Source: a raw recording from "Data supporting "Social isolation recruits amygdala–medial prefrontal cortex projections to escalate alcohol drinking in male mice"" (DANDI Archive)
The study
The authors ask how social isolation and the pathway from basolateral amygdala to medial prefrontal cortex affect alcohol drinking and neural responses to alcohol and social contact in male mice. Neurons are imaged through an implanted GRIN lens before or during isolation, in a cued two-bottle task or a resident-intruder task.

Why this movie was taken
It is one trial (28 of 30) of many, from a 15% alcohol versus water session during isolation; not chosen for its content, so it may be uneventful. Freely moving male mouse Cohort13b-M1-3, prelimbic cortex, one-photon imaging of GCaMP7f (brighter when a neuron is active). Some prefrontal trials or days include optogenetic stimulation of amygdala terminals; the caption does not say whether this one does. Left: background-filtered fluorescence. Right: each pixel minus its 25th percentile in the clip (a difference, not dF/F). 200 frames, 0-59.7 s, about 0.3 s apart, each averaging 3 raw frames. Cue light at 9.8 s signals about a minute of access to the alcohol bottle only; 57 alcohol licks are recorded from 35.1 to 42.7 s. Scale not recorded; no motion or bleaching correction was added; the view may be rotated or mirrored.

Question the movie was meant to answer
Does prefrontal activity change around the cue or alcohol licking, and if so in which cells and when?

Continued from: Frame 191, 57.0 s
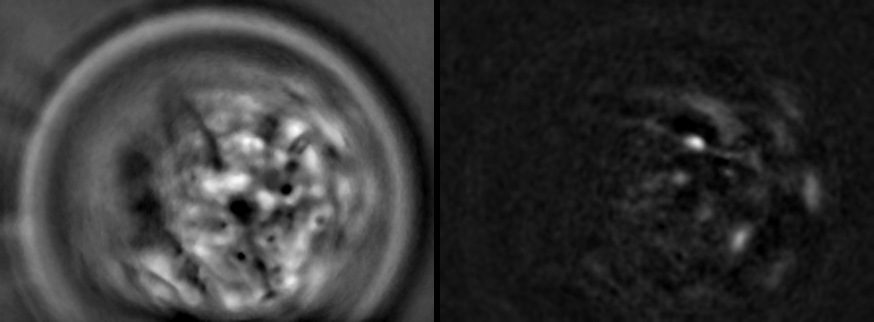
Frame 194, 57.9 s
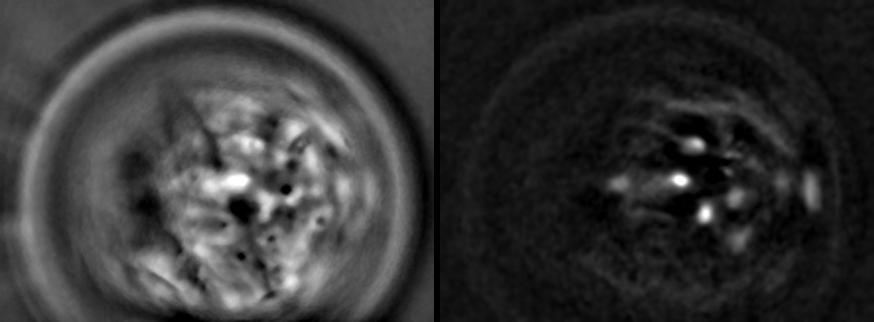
Several prelimbic neurons become active within about a second, the closest this trial has come to a grouped event rather than one cell replacing another. The small round spot flagged at 57.0 s rises steeply by 57.3 s and is very bright by 57.6-57.9 s, also standing out in the filtered fluorescence, so it is probably a neuron firing a strong burst. It overlaps the dim central source seen just before the cue, which may be the same cell. A second soma-sized source, deeper still, climbs at every step from a faint patch. Both start rising before the lens rim and dark bands return, and nearby vessels hardly move, which favours firing.

Dimmer sources join on either side of these cells between 57.6 and 57.9 s. One lies exactly where the edge cell was fading when the clip began, so that neuron is probably firing again; another is the cell that first became active beyond the near-margin cell after drinking. Shared input or a movement-related state could link these onsets, about 15 s after the last lick.

The elongated margin source persists and brightens, supporting a neuron there, while the two cells that dominated after drinking keep dimming, so recruitment is selective. The dark strips between cells probably reflect displacement and background filtering, not inhibition.

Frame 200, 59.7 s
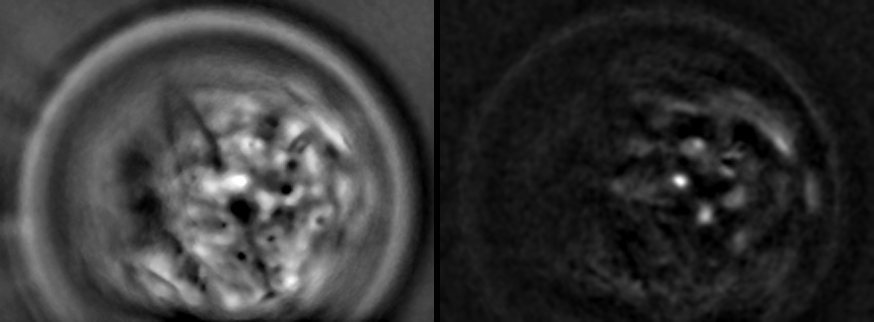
The grouped activity subsides over about 2 s, and its members quiet at different rates. The brightest neuron still stands out at 59.7 s; its display is saturated at the centre, but its flanks have dimmed by about a quarter, so it is probably still spiking at a falling rate. Its bright neighbour dims steadily from about 58.2 s, fitting a burst that ends while calcium clears. The softer source in the edge cell's place halves within about 1.2 s, so calcium signals here can fade fast, which supports repeated spiking as the reason others stay bright for many seconds. The elongated margin source also dims, to a little over half its peak.

The margin next to the arc brightens sharply in the last two frames, where a patch also rose early in the clip and around 37 s, so another cell may be starting to fire; the slight shift here is too small to explain it fully.

Across this trial, prelimbic activity is mostly sparse turnover between individual cells, several of them used more than once, and already under way before the cue. The cue coincides with a brief step in one active cell but no group recruitment. One near-margin neuron, with a dimmer partner, overlaps drinking but starts late and outlasts it; testing whether either is lick-related requires the other trials.

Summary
Prelimbic neurons raise intracellular calcium when they spike, and GCaMP7f reports this as slow brightening. In this trial, activity was sparse and passed between individual cells. Two cells were active at 0 s. A margin source then rose, peaking around 7.5-8.1 s, and a neighbouring round cell joined it from 7.2 s and a small source beside it from 8.7 s, all before the cue at 9.8 s. These carried on across the cue and declined at different rates.

A compact cell emerged at 17.4-18.3 s and stayed active for about 14 s, probably through repeated spiking; it fell fastest at 30.6-34.2 s, before licking, and kept fading through it. During licking (35.1-42.7 s) a near-margin cell and a dimmer, deeper one rose together from 37.5 s; the first peaked around 40.8-42.0 s and tapered by about 50 s. From 45 s the round cell and its small neighbour became active again, and the neighbour alternated with another cell as the strongest between 50 and 55 s. A small group became active at 57.0-57.9 s and partly subsided by 59.7 s. Brain movement was small, clearest around 15.9 and 30.9-31.8 s. It explains the dark-bright bands, but not the large, slow rises along the lens margin, which are probably blurred active cells or processes. Most signals took seconds to halve, much longer than GCaMP7f usually needs, so continued firing is likely, although slow calcium clearance could contribute.

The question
This movie answers the question only partly. Around the cue, no group of cells was recruited: the margin source and round cell were active by 9.6 s and remained so at 11.4-13.5 s. The round cell, level from 8.7 to 9.6 s, did jump by about a quarter in the first frame after the cue and peaked at 10.2 s, but it made an equal jump at 6.9 s with no cue. Around licking, two cells changed in step. The near-margin one was strongest in view at 38.4 s, near its peak through 42.0 s, and still visible at 48.3 s. Both started about 2.4 s after the first lick and outlasted the last, so they overlap drinking without tracking individual licks. Margin sources also began at about 40 and 42 s, before the last lick. Similar bouts occurred far from both events. One trial cannot separate a cue or lick response from spontaneous or movement-related firing, or show whether amygdala input contributes.

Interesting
1. The same neurons seem to be reused. The round cell and its small neighbour, active in that order around the cue, return in the same order at 45-50 s; the edge cell fading at 0 s reappears at 57.9 s; and one elongated source has three bouts between 20 and 34 s. Each recurrence coincides in position to well within a cell width, arguing against exclusive tuning to cue or drinking. Confidence is good, though overlapping out-of-focus cells are possible. Source extraction, with footprints matched across trials, would test this.

2. The compact cell stayed active from about 18 to 32 s and dropped most steeply in the seconds before the first lick. It could reflect waiting, approach or a behavioural state. Sustained activity is fairly certain; its meaning is a guess. Aligning this cell to bottle approach and first lick across trials, with video tracking, would test it.

3. Several cells rose within about a second at 57.0-57.9 s, two of them before the movement signs returned. Shared input or a movement-related state could link them. Confidence is good for those two and for the edge cell, lower for the softer sources. Comparing coactivity with shuffled traces, and with head acceleration, would show whether the grouping exceeds chance or follows movement.

